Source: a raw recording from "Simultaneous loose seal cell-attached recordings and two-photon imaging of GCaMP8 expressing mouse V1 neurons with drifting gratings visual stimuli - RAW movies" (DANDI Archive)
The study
The authors express jGCaMP8 calcium sensors, or jGCaMP7f or XCaMP-Gf for comparison, in mouse primary visual cortex by AAV (synapsin promoter). In lightly anaesthetised mice they combine two-photon imaging with a loose-seal pipette recording of one neuron's action potentials.

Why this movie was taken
It is one of many such recordings, collected to test how quickly and reliably sensor fluorescence reports action potentials. Layer 2/3 cell bodies and neuropil express jGCaMP8f (brighter as calcium rises), about 82 µm deep. Top panel: fluorescence; bottom: dF/F against each pixel's 25th percentile in the clip, black -8.1% to white +65.2%. The pipette-recorded putative pyramidal neuron is about 53% from the left and 55% from the top of each panel; its electrical trace is not shown. Full-field gratings (1 Hz drift) to the opposite eye: 135° 1.8-3.8 s, 360° 5.8-7.8, 90° 9.8-11.8, 315° 13.8-15.8, 45° 17.8-19.8, 360° 21.8-23.8, 180° 25.8-27.8, 360° 29.8-31.8. Pixels 0.42 µm. The clip covers 0-32.8 s in 201 frames, each averaging 20 raw frames (122 Hz; about 0.16 s), so faster changes are blurred. Lightly smoothed; no motion or bleaching correction, so tissue shifts can mimic dF/F changes.

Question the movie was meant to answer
Does fluorescence change in the recorded neuron, other cells or neuropil, and how does any change relate in time to the gratings and to action potentials?

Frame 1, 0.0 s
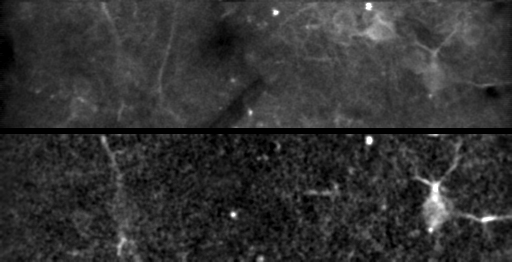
This is a thin slab of superficial layer 2/3 in mouse visual cortex, where pyramidal cell bodies sit among dendrites, axons and synapses. When a neuron fires, voltage-gated channels admit calcium; jGCaMP8f binds it and brightens, then dims as pumps and buffers clear the calcium, typically within a few hundred milliseconds after a single spike. Many V1 neurons prefer particular grating orientations, so the drifting gratings should recruit different cells in turn, while the pipette reports one neuron's spikes independently. The dark oblique shaft ending beside that neuron is probably the unlabelled pipette.

No grating has appeared yet, but one neuron well away from the pipette already has raised calcium. Its soma, its forking dendrites and a process running alongside all stand above baseline, a pattern expected if spikes invade the whole cell, probably spontaneous firing just before or during this frame. Whether that process belongs to the same cell is unclear. A fainter rise follows a dendrite and probably its dim soma on the far side of the field. Most neuropil stays near baseline, arguing against general bleaching or a field-wide event. The recorded neuron shows no distinct rise, in line with the pipette record, which lists no spike this early.

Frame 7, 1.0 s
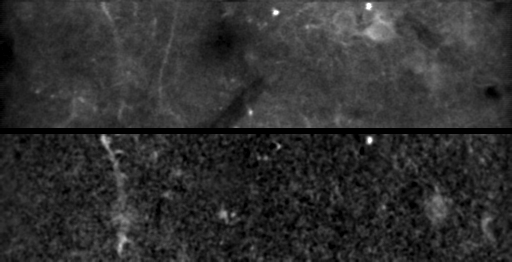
The active neuron far from the pipette clears its first calcium load, then probably fires again, still before any grating. Its signal falls sharply between 0.2 and 0.3 s, recovers through soma, forked dendrites and the side process at 0.7 s, more weakly than at first, and fades again by 1.0 s. The dendrites dim before the soma, as expected where a thin branch has much membrane for extrusion relative to its volume. The side process rises and falls with the cell, which strengthens the case that it belongs to it.

On the far side of the field, the dendrite loses its signal by 0.3 s and regains it from 0.8 s, remaining raised now, so it is not locked to that cell. At 0.8 s a dim oval body about 10 µm from the recorded soma, just off the pipette tip, rises by about 20% and is nearly clear one frame later. It is probably a separate, slightly out-of-focus neighbour, because the recorded soma itself stays at baseline and its pipette lists no spikes yet. Other thin neurites brighten briefly at different moments. Focus shifts could contribute, although a nearby straight dendrite and the bright somata stay steady.

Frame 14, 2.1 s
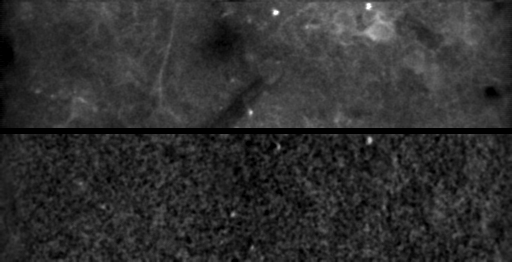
Calcium activity here is patchy and brief, and it dies away just as the first grating begins. The long dendrite on the far side loses most of its signal by 1.1 s, then an oblique neurite nearer the pipette lights up at 1.3 s. By 1.6 s that has gone, and a branched neurite is raised, including the lower part of the straight dendrite I had treated as steady. Because each appears alone, they probably reflect separate inputs, local dendritic spikes or firing of different out-of-plane cells, though a brief focus shift could also reveal a neurite. Two neighbouring puncta beside the pipette brighten at different moments, perhaps spines or boutons.

The cell that fired before the grating keeps a fading somatic signal, with little left by 2.1 s, consistent with slow clearance or some continued firing. The recorded neuron fires its first listed spike at about 2.0 s, 0.2 s into the 135° grating, but its soma shifts only from about 2% below to 2% above baseline by 2.1 s. That single spike is therefore not resolved here. The neuropil is barely above its pre-grating level, so no clear visual response has emerged yet.

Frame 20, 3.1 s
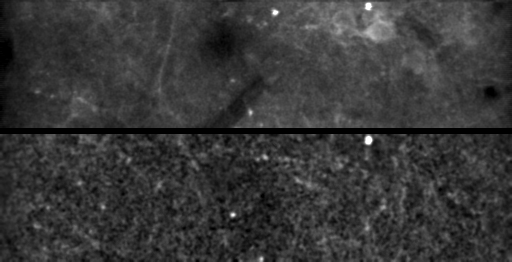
The neuropil now responds to the 135° grating. Its fluorescence climbs over the first 0.6 s and holds about 5% above the pre-grating level across the whole field, as expected when many axons, boutons and dendrites are driven together. Dark vessel-like areas do not gain an equal amount of light, so stray light from the screen is not the cause. In other mice under light anaesthesia, V1 neuropil follows gratings more reliably than single somata do (PMC5519560).

Some of the brighter spots have another origin. From 2.3 s a punctum beside the pipette and a compact body among the bright somata, about 65 µm apart, rise together, while an oblique neurite and a process by the dim far soma join by 2.5-2.6 s. The punctum shrinks by 3.1 s, yet the compact body stays high, longer than a single-spike jGCaMP8f transient would last. The recorded neuron's faint outline also becomes harder to see, so axial movement is likely on top of the neuropil response.

The recorded neuron fires one spike at 2.6 s, but its soma rises no more than the surrounding neuropil, so the spike is hidden. The previously active soma shows no new burst.

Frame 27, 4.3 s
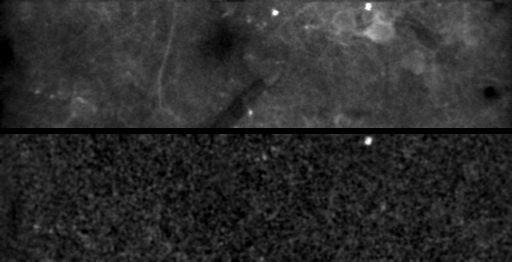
The neuropil loses its visually driven calcium as the 135° grating ends. It stays about 5% above the pre-grating level until offset at 3.8 s and returns to that level by 4.1 s, the speed expected of a fast sensor when synchronous input stops. The compact body is still high at that point, so a return of focus does not explain the whole fall, though the pipette punctum dims over the same frames and some movement may contribute.

A thin neurite beside the compact body probably carries a brief calcium transient just after offset. It is barely above baseline at 3.6 s, stands out sharply at 3.9 s and has nearly gone by 4.1 s, while the neighbouring soma hardly changes. Such speed fits a local dendritic event or a spike in an out-of-plane cell, and one event cannot show whether grating offset caused it. The compact body stays high as the neurite clears, so the two do not share one calcium signal.

The recorded neuron stays at baseline, matching a pipette record with no spikes between 2.6 s and the start of a burst at about 4.3 s.

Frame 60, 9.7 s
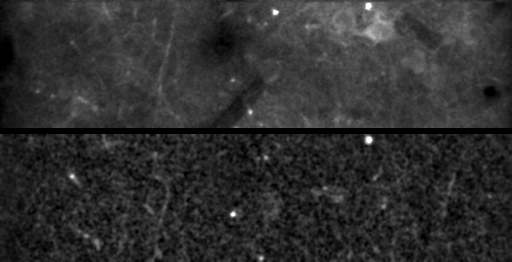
The recorded neuron now fires in bursts that its fluorescence follows only weakly. During six spikes at 4.3-5.0 s its soma rises about 7%, visible as a faint ring by 4.8-5.1 s. The oval neighbour off the pipette tip flares far more strongly at 4.6 s, by nearly 60%, and decays by about 5.2 s, spilling light onto the recorded soma. The neighbour rises again at 7.5-7.7 s, when the pipette lists no spike, so the two are separate sources. Five spikes at 9.3-9.8 s bring a diffuse somatic rise of about 9% at 9.7 s while the surround stays near baseline.

The 360° grating lifts the neuropil by up to about 5%, and this clears within about 0.4 s of offset. The recorded neuron fires once, at 6.0 s, with no resolved rise. Short neurites brighten at 7.4 s and 7.9 s. About 1.1 s after offset, at 8.9 s, a neurite beside the pipette shaft and its bright swelling rise far above baseline and then clear, which fits a local dendritic event or a spike in an out-of-plane cell.

The compact body falls below baseline by 7.9-8.9 s and returns with the pipette punctum from 9.3 s, so axial movement continues.

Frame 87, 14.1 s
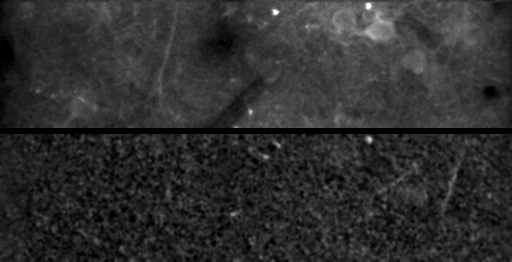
Separate neurons fire brief calcium bursts late in and after the 90° grating, the clearest activity in other somata since the first seconds. Several neurites rise first, at 10.0-10.2 s. A curved one across the field clears and rises again at 10.8-11.2 s, followed by a thick, bright one beyond the bright somata at 11.2 s. Both are clear by 11.8 s. At 11.6-11.8 s a round soma nearby, with a short process, rises by more than 50%. Neighbouring somata stay flat, so focus cannot explain it; probably a burst of spikes. It falls to about 15% by 12.3 s and 7% by 13.1 s, then rises again to 17% at 13.6 s, perhaps from further spikes.

At 12.5 s, 0.7 s after offset, a different soma and its dendrite rise by about a third and clear within a second. The staggered timing could mean different tuning, offset responses or spontaneous firing; one trial cannot decide. The neuropil responds only weakly to 90°, by about 2%.

The recorded neuron gives no resolved rise for one spike at 10.6 s. Three spikes at 12.1-12.3 s, just after offset, raise its soma about 7%. Another group starts at 14.1 s, too recent to show. The compact body's dip at 11.8 s and its return fit axial movement.

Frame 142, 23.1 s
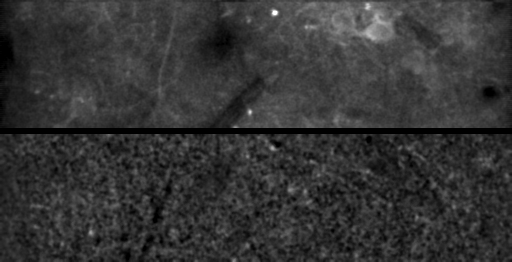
The recorded neuron gives its clearest calcium rise so far between gratings. During eight spikes at 20.5-21.1 s, beginning 0.7 s after the 45° grating, its soma reaches about 19% at 21.0 s while the surround stays near 5%, brightening as a ring with a process leading away as calcium fills the cytoplasm around the nucleus. It falls below 8% by 21.5 s. Smaller rises follow three-spike groups: about 10% at 14.4 s, partly neuropil, 12% at 18.0 s and 12% at 22.0 s. All three groups begin within about 0.3 s of a grating's start. In boutons, jGCaMP8f decays about three times more slowly after ten spikes than after one (PMC12045362), which favours seeing bursts. A soma among the bright cluster also rises at 21.0 s, hinting at shared spontaneous input.

The neuropil rises about 5% with 315°, 6-8% with 45° and up to 6% with 360°, and mostly subsides after each grating.

The oval neighbour flares at 15.1 s, masking any signal from two recorded spikes at 15.0 s, and again at 19.3 s without any recorded spike. The swelling along the pipette shaft, a different structure, flares at 16.1-16.4 s. A thick dendrite at the field's edge is raised at 18.7-19.7 s. Late in the 360° grating the straight dendrite's below-baseline streak probably reflects displacement.

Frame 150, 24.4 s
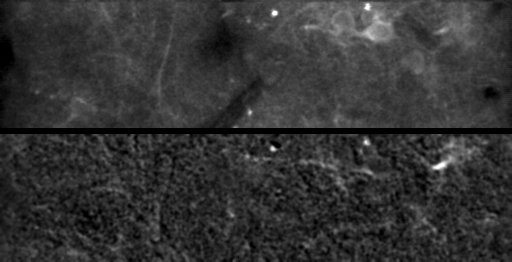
A thick, short neurite beyond the bright somata, beside the dark vessel-like gap, carries a fast calcium rise about 0.6 s after the 360° grating ends. It is near baseline at 24.3 s and among the brightest structures at 24.4 s, with a diffuse rise behind it that is probably out-of-focus dendrite or nearby neuropil. The neighbouring somata do not fill with signal, so this is probably a local dendritic event or firing of an out-of-plane cell.

Around grating offset, a small punctum beside the pipette shaft, perhaps a bouton or spine, lights up by 23.9 s, holds at 24.3 s and has largely faded by 24.4 s. The compact body switches from below baseline to bright in the same step, and thin crescents outline the somata, which points to movement. The punctum fades while the body persists, so a brief calcium transient remains possible.

The recorded neuron shows no distinct rise, and there is no broad neuropil response at offset.

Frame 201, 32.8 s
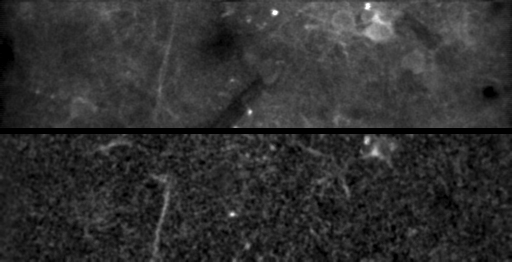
The recorded neuron follows the 180° grating with a burst that its calcium signal reports clearly. After offset, six spikes at 28.2-29.1 s hold its soma 15-18% above baseline from 28.7 to 29.2 s, as a ring well above the surround, and it drops by about half by 29.5 s. During the grating it fires seven spikes between 26.0 and 27.6 s, and its soma reaches 18% at 27.7 s. The neuropil, up about 5%, supplies part of that rise. Two spikes at 24.6 s give about 8%.

Also at 24.6 s, several neurites and a soma of the bright cluster with its dendrite rise together, and the neurites fade over about half a second. Shared spontaneous input is plausible.

The last 360° grating brings only a brief neuropil rise, which fades before offset, while single spikes at 30.0 and 30.9 s leave no clear step. At 32.3 s, 0.5 s after offset, the swelling beside the pipette shaft flares with a short adjoining process, as it did more weakly at 28.4 s, and largely clears by 32.8 s. Because the surrounding tissue stays dark, this is probably real calcium entry.

At 32.8 s the straight dendrite, a curved far neurite, the shaft punctum and a star-shaped signal beside a bright-cluster soma rise together. The compact body returns and the dendrite's shape changes in the same step, so axial movement probably contributes.

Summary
In this patch of layer 2/3, neurons load calcium when they spike, jGCaMP8f brightens as it binds that calcium, and extrusion and buffering restore baseline. Somatic activity was sparse. One neuron far from the pipette filled soma and dendrites at 0.0 s, dipped, rose again at 0.7 s and had nearly cleared by 2.1 s. Two other somata burst around the 90° grating, at 11.6-11.8 and 12.5 s. An oval neighbour at the pipette tip flared repeatedly, most strongly at 4.6, 15.1 and 19.3 s. Isolated neurites lit briefly throughout. The recorded neuron rose with its spike bursts, most clearly at 21.0 and 28.7-29.2 s. The neuropil brightened by a few per cent with most gratings and mostly subsided afterwards. A compact body among the bright somata and a punctum about 65 µm away brightened and dimmed largely together, so axial movement accompanied the real calcium signals.

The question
Yes for all three, with limits. The neuropil rose about 2-6% on average during seven of eight gratings, within about half a second of most onsets. The last 360° gave only a brief rise. Similar neuropil responses are known in lightly anaesthetised V1 (PMC5519560). Other somata and neurites changed clearly, but in no consistent relation to the gratings. The recorded neuron's fluorescence followed its pipette-recorded spikes (correlation about 0.6 after subtracting the surround): eight spikes gave about 19%, five or six spikes 7-18% and three spikes 7-12%, including some neuropil signal, while single spikes were not resolved in 0.16 s frames. Fewer than half of its 56 spikes fell during gratings, which filled half the time. It did fire within 0.5 s of onset in seven of eight gratings and 0.3-0.8 s after offset in six. That hints at onset and offset responses, but the pattern was noticed afterwards in one short clip. With most directions shown once, tuning cannot be judged.

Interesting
1. The early active neuron has conspicuous dendrites at 0.0 s but almost disappears from raw fluorescence by 2.1 s. Quiet cells may be nearly invisible at rest, so counts from baseline images would miss them. Fairly sure, though focus may contribute; a co-expressed calcium-insensitive red marker would test it.

2. Two bright sources near the recorded soma could be mistaken for it or for each other. The oval neighbour at the tip flares at 0.8, 4.6, 7.7, 15.1 and 19.3 s, several times without any recorded spike. A swelling along the shaft flares at 8.9, 16.1-16.4, 28.4 and 32.3 s, within about 1.1 s after a grating ends. Four main flares cannot establish an offset response. Fairly sure they are separate; faster volumetric imaging over many trials would identify both.

3. In the kymograph, the compact body stays bright for seconds, overlapping several gratings but also blank periods, and weakens after about 20 s. Movement with slow focal drift is likelier than calcium. The neuropil still rises with later gratings when this body is dim, so movement alone does not explain the visual response. Axial tracking with breathing and pupil recordings could test this.

